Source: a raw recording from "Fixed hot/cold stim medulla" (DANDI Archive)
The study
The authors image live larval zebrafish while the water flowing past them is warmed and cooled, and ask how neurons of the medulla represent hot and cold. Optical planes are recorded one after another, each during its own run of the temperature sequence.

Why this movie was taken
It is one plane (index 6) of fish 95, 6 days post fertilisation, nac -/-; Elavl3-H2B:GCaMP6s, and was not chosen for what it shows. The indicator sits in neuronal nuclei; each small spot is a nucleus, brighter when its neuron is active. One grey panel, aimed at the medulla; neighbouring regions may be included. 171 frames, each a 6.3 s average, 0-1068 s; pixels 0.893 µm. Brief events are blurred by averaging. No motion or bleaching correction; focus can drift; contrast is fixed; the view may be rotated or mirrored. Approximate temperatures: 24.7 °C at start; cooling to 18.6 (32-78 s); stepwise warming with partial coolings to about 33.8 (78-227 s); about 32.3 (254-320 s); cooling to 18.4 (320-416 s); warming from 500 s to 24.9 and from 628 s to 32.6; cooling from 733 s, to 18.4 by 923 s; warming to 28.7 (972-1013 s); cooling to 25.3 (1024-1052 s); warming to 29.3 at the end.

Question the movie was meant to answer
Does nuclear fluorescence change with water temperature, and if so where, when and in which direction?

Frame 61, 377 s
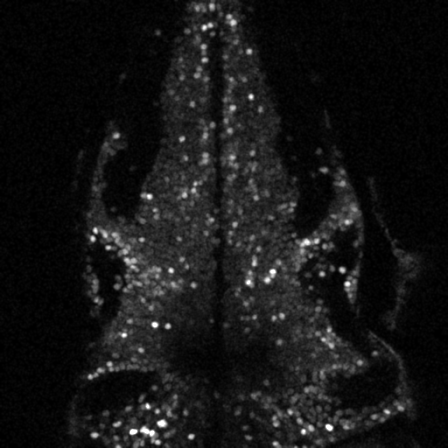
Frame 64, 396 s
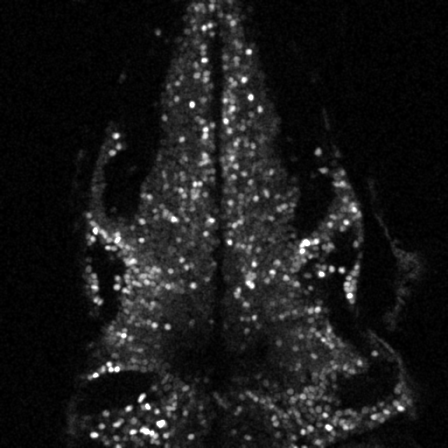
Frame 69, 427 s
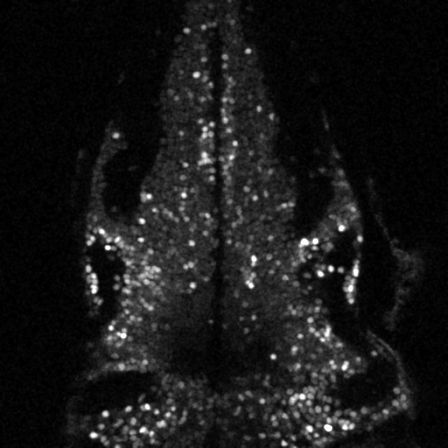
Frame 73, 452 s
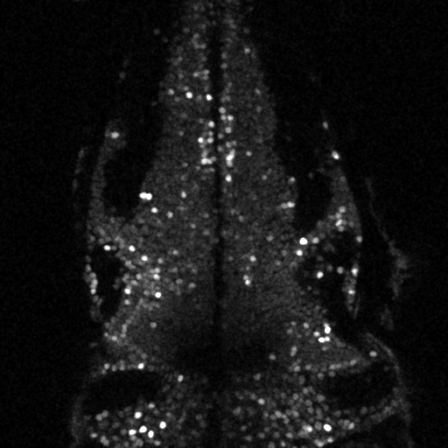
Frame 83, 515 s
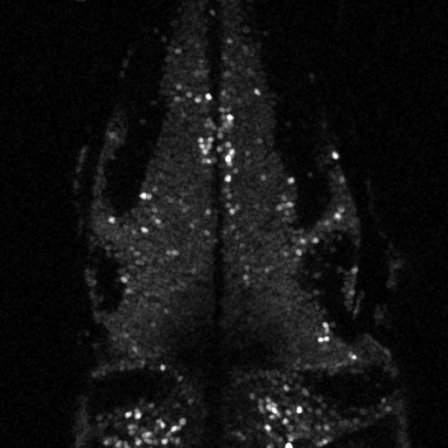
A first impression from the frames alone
Similar temperatures and planes, different cold response: recruitment may depend on cooling speed or history. In the second cooling, border nuclei are bright by 352 s and the patch brightens from 364 to 377 s. If cooling is linear, the water is then about 26-24 °C. In the third run, the water passes through a similar range by 792-854 s and the patch stays near baseline. The planes look well matched: both show the lateral pair beside the ear, the fading compact hot group and similar cavity outlines. Level alone therefore does not predict firing. The second cooling is uninterrupted and somewhat faster, while the third slows into a pause near 24-25 °C. A rate detector, a contrast detector, or adaptation during the slower descent could explain this. A small remaining temperature or depth difference is the main alternative.

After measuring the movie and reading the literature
Cold response depends on recent cooling history
In larval zebrafish, most brain cells that light up in the cold are brighter when water passes 25 °C during an unbroken cooling than when cooling has almost stopped near 24-25 °C, and most fade after cooling slows, so their average signal depends on recent change as well as on the temperature itself.

Neurons that switch on as water cools could be thermometers, or could report change relative to what the fish has just felt. The first reader thought a hindbrain patch answered the second cooling but not the third at similar temperatures. A corrected version holds.

What could not be tested comes first. Ramp speed and starting temperature are never varied independently, each movie contains one trial of each ramp, and only a piecewise temperature summary is available. Model fits did not separate a contrast rule from a rate-times-level rule.

The patch does not stay at baseline in the third cooling. Both descents give similar signals to about 26 °C; the third peaks near 804 s as its ramp ends, then fades. Near 25 °C, 244 of 264 cold-activated nuclei are brighter in the unbroken second cooling than late in the pause, mean 3.29 against 1.14. Dividing out tissue brightness leaves 210 of 264 and about a twofold difference; nuclei with the best local image match show the same gap. The effect also covers the mirror side, medial column and tectum.

The strongest evidence is within one run. From ramp end to late pause the mean falls in all six planes from three fish, though the water still cools slightly: 897 of 1194 nuclei fade, 813 after gain correction. A quarter to a third do not, so the statement concerns the population mean and most cells, not all. The excess in the second cooling holds in five of six planes, 879 of 1057 nuclei; the sixth changed brightness between runs and does not support it.

Level alone thus fails for the mean. Pure rate is doubtful, because the first cooling was nearly as steep as the second but its curve overlaps the last one; depth matching is poor at those colder temperatures. Against a simple adaptation story, the left patch reaches similar peaks in all three coolings, decay at the last cold plateau is slower, and the few heat-preferring nuclei also fade in the pause. Cause and site, whether skin, ganglion or hindbrain, are untested.

Averaging and display cannot produce changes over tens of seconds; drift and brightness could contribute and do not remove the effect in the five usable planes.

Adapting cold responses are known. Mouse lamina I cooling neurons fade in steady cold, but there end temperature mattered most and ramp speed little. What is left as new is a shift with history, in larval fish, of the temperature at which the population responds. The study's own paper was not available and may report it.

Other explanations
Level-only coding of the population mean: rejected, about 0.05. The mean falls while temperature still falls, in 6/6 planes, after gain and local-match checks. Single cells vary: 297/1194 do not fade raw and 381/1194 after gain correction, so some may be level-coding.
Rate alone, or rate x level, without a shifting reference: about 0.3. It explains the pause; rate x level did best held-out in four of five planes. Pure rate struggles with first v second cooling.
Depth shift, different nuclei: about 0.1 as the main cause near 25 °C, because the best-matched half shows the same difference; still serious at 20-22 °C, where matches to later frames are 0.94-0.96.
Brightness change or out-of-focus light: a real contributor. Correcting for it removes part of the size and some cells, not the direction, in the five usable planes.
Temperature-log curvature or lag: about 0.1 as a contributor; it cannot by itself make the signal fade during continued cooling (inference).
Release from earlier heat: heat-preferring nuclei also fade as cooling proceeds, so part of the fading may be shared decay or state change, not cold-specific.
Slow indicator decay: can delay fading but not start it, and lag would weaken the faster ramp (inference).
Bleaching: first and last curves overlap, so monotonic run-down does not fit.
Arousal or movement: possible amplifier; tectum also rises. Untested, no behaviour supplied.

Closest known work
PMC8374708 (opened, keyword passages), the nearest: mouse lamina I projection neurons in vivo. Same: cooling responses decline during steady cold. Different: ramp speed had little effect on response size and end temperature mostly set it; ramps 0.2-2 °C/s on a paw. Left as new: larval fish, about 0.1 °C/s, and a shift with history of the temperature at which the population responds.
PMC10624821 (opened, keyword passages): fly higher-order thermosensory neurons track rate of change in both directions; faster rates, different animal.
PMC13171105 (opened, keyword passages): mouse cold-selective lamina I cells; notes likely adaptation of Trpm8 afferents; no matching ramp test in the passages read.
PMC10770330 and PMC9701816 (not opened; abstract openings): worm and fly larval responses to rapid or slow temperature change.

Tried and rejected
Level-only curve for the mean: rejected. Choosing between rate x level and contrast: not achieved. Dark-cavity area as a depth measure: too coarse. Flat-cell control: at most 5 nuclei in any plane. First local-match test returned no values in five movies and was repeated with another measure. Comparison at 27 °C is inconsistent: second run higher in two planes, lower in two, equal in one, and lower in the changed plane. rec_16127416 fails the between-run test: 16/137 cells higher in the second pass raw, 67/137 gain-corrected; at 20-22 °C only 29/137 exceed the last cooling.
Could processing have made it? Averaging 15 raw frames blurs events to 6.3 s, far shorter than the tens of seconds at issue. Fixed contrast clips few pixels, and gamma was inverted before measurement. The excerpt drops only the last 11 raw frames. Uncorrected depth drift and brightness were the real risks and were tested.

